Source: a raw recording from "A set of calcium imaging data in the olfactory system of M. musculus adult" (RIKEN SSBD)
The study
In vivo two-photon calcium imaging of the adult mouse olfactory system, from sensory neurons to mitral/tufted (M/T) cells, comparing activity during nasal airflow and during odors at several dilutions.

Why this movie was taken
It is one trial of a concentration series that also has blank and acetophenone-mixture trials. Living, tracheotomized mouse; olfactory bulb M/T cells expressing GCaMP3 (brighter when calcium rises), probably dendrites in glomeruli (inferred). Odor: mixture containing guaiacol, 1:300 (from the file label; proportions unknown). Artificial sniffing, one cycle per 0.6 s (inferred). Stimulus times are not recorded; onset near 55 s is inferred from sampled trials of the series, and offset is unknown. Both panels show the same 509 x 24 µm strip, 0.66 µm per pixel. Top: fluorescence, lightly smoothed. Bottom: dF/F against the 48-53 s mean, blurred by 4 µm: black no change, red +30%, yellow +80%, white +150% or more, blue -25%, cyan -50%. 207 frames, 0.106 s apart, each the mean of 3 scans, covering 48.0-69.8 s of a 73 s recording. No motion or bleaching correction; detector offset not subtracted.

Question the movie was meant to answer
Does M/T cell calcium change during the trial and, if so, when, where along the strip and in which direction, and does it follow the sniff cycle?

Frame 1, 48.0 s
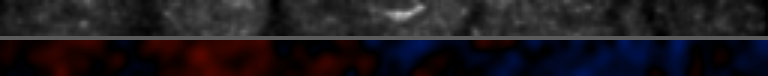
The strip most likely crosses several glomeruli of the olfactory bulb, where axons of sensory neurons sharing one receptor type excite the dendritic tufts of mitral and tufted (M/T) cells, while periglomerular and other local interneurons restrain them. The mottled GCaMP3 patches, roughly 100 µm wide and split by dim gaps, fit dendritic neuropil divided by periglomerular borders or vessels. The short, bright, curved structure in the middle patch is probably a thicker dendrite or a strongly expressing cell; its brightness alone does not prove high activity.

In other work, airflow itself can drive sensory neurons, partly through mechanosensitivity, so M/T calcium can follow sniffing even without odor. Here the tracheotomy separates breathing from nasal flow, and a pump probably sets the 0.6 s sniff. The trial asks what the guaiacol mixture adds to this rhythm: excitation where matching receptors feed a glomerulus, suppression where inhibition dominates, or no change.

The cells are now in their pre-odor state. Calcium is close to its own baseline everywhere, slightly above it in the patches on one side of the bright structure and slightly below it on the other. This shallow split could reflect different sniff phases, spontaneous activity or small tissue movement; one frame cannot separate them.

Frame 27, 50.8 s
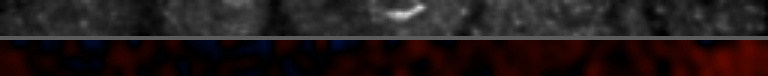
The M/T dendrites already follow the artificial sniff before any odor. In every patch except the middle territory around the bright structure, calcium rises and falls about every 0.6 s, by only about 4-7% either side of baseline. Beyond the bright structure the high points come near 48.3, 49.0, 49.6, 50.2 and 50.8 s, and the two patches on the other side peak at about the same time or up to 0.1 s later. The split at 48.0 s is therefore the falling side of one cycle, and at 50.8 s the opposite end is at its peak while the other side is still rising. The dip near 49.4 s is an ordinary trough.

Airflow-driven input reaching glomeruli at slightly different sniff phases explains this best. In other work, moving air alone locks sensory neurons to the sniff, at least partly through mechanosensation [PMC7378796]; trace odor in the airstream could contribute. The middle territory, scanned at the same moments, moves only about 1-3%, and the bright structure keeps its place, so brain pulsation or a shared focus shift is an unlikely cause. The weak middle rhythm suggests that its receptors are poorly driven by airflow.

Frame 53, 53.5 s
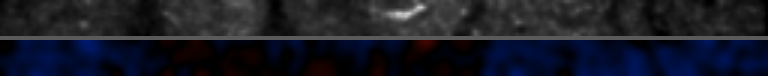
The M/T dendrites keep following the sniff before the inferred odor onset, and no glomerulus holds a rise or fall. The patch between the two dim gaps swings most, peaking at 50.9, 51.5, 52.0, 52.7 and 53.3 s at about +5 to +11%. The patch beyond the bright structure peaks up to about 0.1 s earlier, so at 52.1 s the first is still high while the second has turned down, and at 53.5 s most patches are in a trough.

These bounded, staggered swings recur with every 0.6 s cycle. They fit sister dendrites in each glomerulus sharing airflow-driven input that arrives at a characteristic phase, and a field-wide focus shift would not produce them. The size of individual peaks varies, probably through noise and ongoing network activity. The middle territory drifts slowly up to about +5% between 50.9 and 51.5 s and returns, without a clear sniff rhythm. This slow drift is more likely spontaneous activity or slight optical change than sensory drive.

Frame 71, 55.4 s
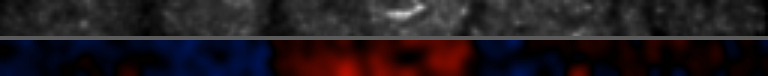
The M/T dendrites of the middle glomerular territory, around the bright structure, have probably begun responding to the odor. They stay within about 3% of baseline through 55.3 s, then rise to roughly +10-15% at 55.4 s, in spots that stop at the dim gaps on both sides. This bounded rise fits receptor neurons matching the mixture starting to drive one glomerulus, or two adjoining ones, close to the inferred onset. It is barely larger than a good airflow peak, so it could still fail to persist; but this territory has hardly followed airflow until now, which makes a new input more likely. The bright structure itself changes little in relative terms.

The other patches continue their sniff rhythm. The patch between the two dim gaps peaks at 53.8, 54.5 and 55.1 s, every 0.6 s, and its low state at 55.4 s is the expected trough, with no need to invoke lateral inhibition.

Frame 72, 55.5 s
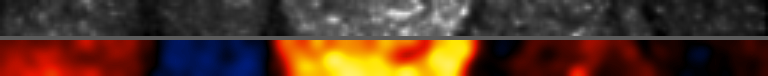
The M/T dendrites of the middle territory are now strongly excited, which makes an odor response much more likely than a large airflow response. In about 0.1 s their calcium climbs from roughly +10-15% to +70-90%, more than ten times their pre-odor wavering. Many fine dendritic spots brighten together and the rise still stops at the dim gaps, as expected if shared receptor input and excitation between sister cells recruit a whole glomerulus at once. Persistence remains to be tested.

The bright structure rises only to about +30%, probably because its high resting fluorescence makes the same added signal a smaller fraction.

The far-end patch beyond the two dim gaps also rises, to roughly +20%, while the patch between them stays about 8% below baseline. Activity is therefore not simply spreading sideways. That low patch can still be in its sniff trough, which normally reaches about -5%, though inhibition from its active neighbours is now a fair alternative. A failure to rise at its next expected peak, near 55.7 s, would favour suppression.

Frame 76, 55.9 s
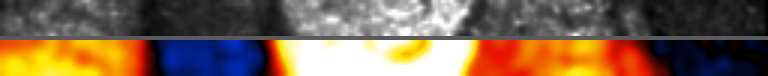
The M/T dendrites add a second step of excitation to the first, as expected if a new sniff delivers more odor before calcium from the last has cleared. The middle territory climbs by 55.6 s, pauses, then reaches about +150% or more at 55.9 s, roughly 0.5 s after its first sharp rise. The far-end patch pauses near +35-40% and steps to about +70% in the same frame. This persistence makes an odor response the best reading, although GCaMP3's slow decay also helps sum the steps.

The patch beyond the bright structure jumps from about +18% to +50%, so its receptors probably respond more weakly or later.

The patch between the dim gaps misses its expected peak near 55.7 s and sinks to about -13%, roughly twice as deep as its pre-odor troughs. This favours suppression, through periglomerular or short-axon cells driven by active glomeruli, or through loss of its own airflow-driven input. In other work, suppressed M/T calcium was nearly always accompanied by reduced glutamate input to the same glomerulus [PMC8059884], so lost drive deserves equal weight. The opposite end stays near baseline and is not yet recruited.

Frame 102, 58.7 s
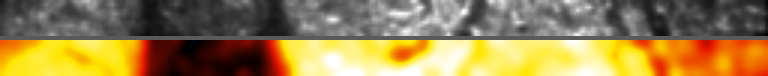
The odor response now recruits glomeruli in sequence and makes each of them follow the sniff strongly. Every 0.6 s the far-end patch swings between about +70% and +105-115%, and the patch beyond the bright structure between about +100% and +130-140%. The opposite end joins last and builds sniff by sniff, with peaks of +27, +44 and +54% at 56.4, 57.0 and 57.5 s. Weak receptor input that sums over sniffs, or brief early inhibition, could delay it. It now peaks after the patch beyond the bright structure by roughly 0.1-0.2 s, although they peaked together before odor. The odor therefore shifts when in the sniff a glomerulus is active.

The middle territory peaks above +150% through about 57.8 s, but its peaks ease by 58.5 s to roughly +140-150%, and its troughs fall to about +120%, probably through receptor adaptation or growing inhibition. The other excited patches barely decline, which argues against bleaching.

The patch between the gaps starts near -10 to -13%, but its level and rhythm return gradually: peaks climb from -9% at 56.1 s to +6% at 58.6 s. In the no-odor trial it peaks at +10% or more on these sniffs. Suppression is therefore tied to odor and is fading, or is being offset by weak excitation.

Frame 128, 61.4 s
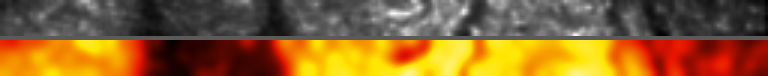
The odor response of the middle glomerulus is adapting sniff by sniff, while the patch between the dim gaps escapes suppression. Middle peaks fall steadily, from about +130% at 59.1 s to +102% at 60.3 s and +73% at 61.4 s, with a trough between each pair. The far-end patch declines more slowly, to about +81% at 60.9 s, and the patch beyond the bright structure still peaks near +114%. Only at 61.4 s do both drop together, to about +61% and +78%.

The odor is probably present for most of this decline. With the guaiacol mixture nine times more dilute, the same middle territory holds near its maximum until 60.8 s. Strong, concentration-dependent adaptation of sensory input fits; in other work, glutamate input to M/T dendrites that was steady at low concentration became highly adapting at higher ones [PMC8059884]. The opposite end eases slowly, from peaks near +50% to +38%.

The patch between the gaps follows each sniff, with peaks rising from about +10% to +22% at 61.0 s before falling back. In the dilute trial it stays suppressed until 60.8 s. Fading inhibition from the adapting neighbour, or weak odor excitation at this concentration, could both explain its escape.

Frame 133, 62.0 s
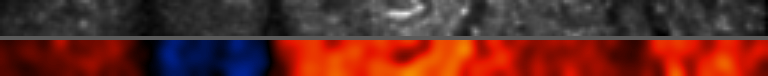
Most odor-excited M/T dendrites now lose calcium quickly, as if odor drive has stopped after the sniff near 61.4 s. Through a full cycle without a new step, the far-end patch drops from about +60% to +13%, the patch beyond the bright structure from +78% to +22%, and the middle territory from about +72% to +37%. Calcium and GCaMP3 decay after lost input fit. In trials of the more dilute guaiacol mixture and the acetophenone mixture, the excited patches collapse at about the same time, so the shared cause is probably odor offset near 61-61.5 s, coming on top of the middle territory's earlier adaptation.

The opposite end instead rises from about +23% to +44% by 61.8 s and falls to +30%. This is its own sniff peak, about 0.6 s after the last and late in the cycle as during the odor, so it still receives or retains sniff-timed drive. The opposite direction also argues against bleaching or a focus shift.

The patch between the gaps falls from about +10% to -8%, close to an ordinary sniff trough. Odor-related excitation that lifted its rhythm has probably ended; new inhibition is not needed to explain one trough.

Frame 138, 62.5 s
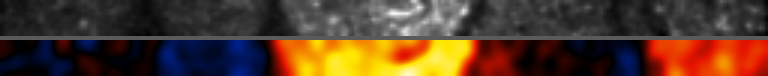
The M/T dendrites of the middle territory are driven again, one step per sniff, while two other odor-excited patches finish decaying. Calcium in the middle climbs from about +37% at 62.0 s to +60% at 62.2 s, sags to about +51%, then jumps to roughly +70-90% at 62.5 s, still stopping at its borders. The peak at 62.2 s is followed by a new rise within the next sniff, as in its earlier sniff-driven steps. If the odor has ended, residual odor may still activate its probably more sensitive receptors, or these receptors may be recovering from adaptation as the odor thins. Rebound from inhibition could look similar.

The far-end patch reaches baseline and the patch beyond the bright structure falls to about +6%, so their odor excitation has nearly gone. The opposite end keeps its late sniff rhythm, from about +25% up to +42% at 62.4 s, so input is fading selectively.

The patch between the gaps rises from -8% to about +3% at 62.3 s, then returns to -7%. This brief swing is its ordinary sniff rhythm, with no sign of steady inhibition.

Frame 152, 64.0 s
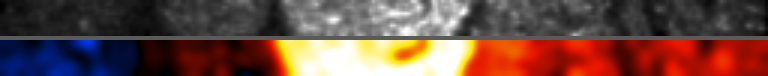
The M/T dendrites of the middle territory enter a second strong wave of excitation, so their response had not simply ended. Calcium peaks at about +128%, +133% and +136% at 62.8, 63.3 and 64.0 s, with troughs near +98% between, so each sniff drives it. It regains about three quarters of its first maximum.

The patch beyond the bright structure climbs gradually from about +6% to +30%. The opposite end keeps swinging, with peaks near +40% and troughs near +20%; its low level at 64.0 s is near a trough. The once-excited far-end patch sinks to about -8% and loses its sniff rhythm.

Renewed odor delivery would probably have re-excited the far end too. The wave is absent when the guaiacol mixture is nine times weaker, and small and brief with acetophenone at this same dilution. That favours sensitive receptors, strongly adapted by high odor, becoming responsive again as residual odor falls. A circuit off-response is possible: in other work, mitral cells occasionally showed one, while tufted cells did not [PMC4219419]. The patch between the gaps swings from about -8% at 63.8 s to +8% at 64.0 s, its normal sniff-timed input.

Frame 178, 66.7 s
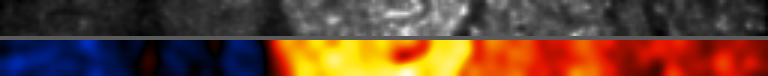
The middle territory's second wave is fading, but every sniff still drives its M/T dendrites. Peaks fall from about +136% at 64.0 s to +123% at 65.1 s and +107% at 66.3 s, and troughs from about +103% to +75% at 66.6 s. Passive GCaMP3 decay cannot explain repeated rises of 25-30 points. Residual odor on sensitive receptors or a prolonged off-response, gradually weakened by clearance, adaptation or inhibition, would fit.

The patch beyond the bright structure strengthens instead, its peaks growing from about +44% at 64.7 s to +49% at 66.5 s. The opposite end peaks with it, near +30-40%, and both lag the middle by roughly 0.2 s. Weaker or delayed input would do this; inhibition from the middle earlier in the sniff is another possibility.

The patch between the gaps keeps a rhythm like its pre-odor one, swinging from about -7% to +9% every 0.6 s. The far end stays near -9% and shows almost no sniff modulation, so it has lost its airflow response as well as its odor response. Adapted receptors that no longer follow airflow, or sustained inhibition, could explain this better than a sniff trough.

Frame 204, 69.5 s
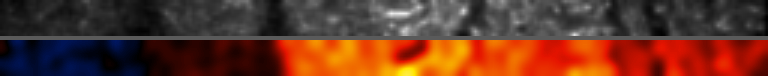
The middle territory's M/T dendrites lose much of their second wave, sniff by sniff, but remain clearly driven. Their peaks fall from about +100% at 66.9 s to +85% at 67.5 s, +76% at 68.1 s and +58% at 69.4 s, and their troughs from about +75% to +44%. The decline is gradual and goes well beyond a sniff trough. It probably reflects odor clearance, adaptation or growing inhibition.

The patch beyond the bright structure and the opposite end nearly hold their peaks, at about +47-51% and +27-33%. They peak when the middle is low and dip when it peaks, as at 68.1 s, because they follow the sniff about 0.2 s later. This recurring opposition argues against a focus shift and fits input reaching glomeruli at different phases.

The patch between the gaps keeps its normal rhythm, within about -5 to +11%. The far end creeps from about -9% to -4%, and small peaks reappear near 67.6 and 68.8 s, so its suppression or lost airflow drive is slowly recovering. Late in the trial, neither excitation nor suppression has fully returned to baseline.

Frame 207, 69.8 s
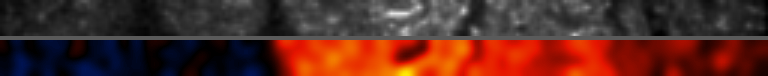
The M/T dendrites end the movie partway through one more sniff cycle, with glomeruli turning down and up in sequence. The patch between the gaps goes first, from about +6% to -5% by 69.7 s, then begins to recover. The patch beyond the bright structure and the opposite end rise until 69.6 s, to about +47% and +27%, then drop to roughly +30% and +13%. These sizes and delays match their previous cycles. The stagger is hard to explain by one shared focus shift.

The middle territory falls to a trough of about +37% at 69.7 s and turns up to about +42% at 69.8 s. This trough is lower than the +44% of the previous one, so its slow decline continues beneath the sniff rhythm. The far end remains about 3% below baseline, close to recovery.

Across the trial, the mixture probably excited four glomerular patches, suppressed the one between the gaps for the first sniffs, and altered the size and timing of their sniff rhythm. The late wave's cause stays open without a recorded odor offset.

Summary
In the olfactory bulb, sensory neurons sharing a receptor excite M/T dendrites within a glomerulus, while local interneurons restrain them. Before odor (48.0-55.3 s), M/T calcium in four patches followed the 0.6 s sniff by about 4-6%, probably through airflow; the middle territory hardly did. At 55.4 s the middle began rising within sharp borders and climbed in two sniff-like steps to +150% or more by 55.9 s. The far-end patch followed almost at once, the patch beyond the bright structure slightly later, and the opposite end by 56.4 s. All then rose and fell with each sniff. The patch between the gaps sank to about -13% and regained its level and rhythm between about 56.5 and 58.6 s. The middle adapted steadily from about 58 s, and most remaining excitation collapsed at 61.4-62.0 s, probably at odor offset. The middle then rose again, to about +136% at 64.0 s, while the far end sank to about -9% and lost its rhythm. By 69.8 s the middle was still near +42% and the far end slightly below baseline.

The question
The movie answers it well for this trial. M/T calcium clearly changes: strong excitation begins at 55.4-55.5 s, close to the inferred onset, and is widespread until about 61.5 s. Direction depends on the patch: four rise, while the patch between the gaps falls at first. The far end reverses from excitation to weak suppression. Calcium follows the sniff: before odor in four patches, and during odor in all five, with the strongly excited ones swinging by tens of percent. Phase also changes with odor. The blank trial shows the same rhythm, with peaks up to about 20% from about 54 to 61.5 s, but no large response and no suppression between the gaps. The odor mixture is therefore the likely cause of the large changes, though guaiacol's own share is unknown and each condition is one trial. The sniff phase and valve times are unrecorded.

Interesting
1. The middle territory adapts during the odor and then has a second wave (62.2-64.0 s and later). The wave is missing with guaiacol nine times more dilute and small with acetophenone at 1:300. Strongly adapted receptors may recover as residual odor falls; a circuit off-response is the alternative. The wave is certain; its cause is not. Record odor concentration, vary duration and dilution, and image receptor-neuron terminals alongside M/T dendrites.

2. The patch between the gaps falls when its neighbours rise, then escapes within about 2-3 s. In the dilute guaiacol trial it stays suppressed for nearly the whole odor, and in the blank it is not suppressed. I am confident of odor-linked suppression, but not of its source: inhibition or lost sensory drive. In other work, suppressed M/T calcium nearly always came with reduced glutamate input [PMC8059884]. Image glutamate input and calcium together, and silence periglomerular or short-axon cells.

3. Odor changes when each glomerulus peaks within the sniff. The opposite end peaked together with the patch beyond the bright structure before odor, but about 0.17 s later during it; late in the trial both trailed the middle by about 0.2 s. Receptor sensitivity or inhibition may set this delay. I am fairly sure of the shift during odor, which recurs in three odor trials. Align repeats to recorded sniff phase across dilutions, using a faster indicator.

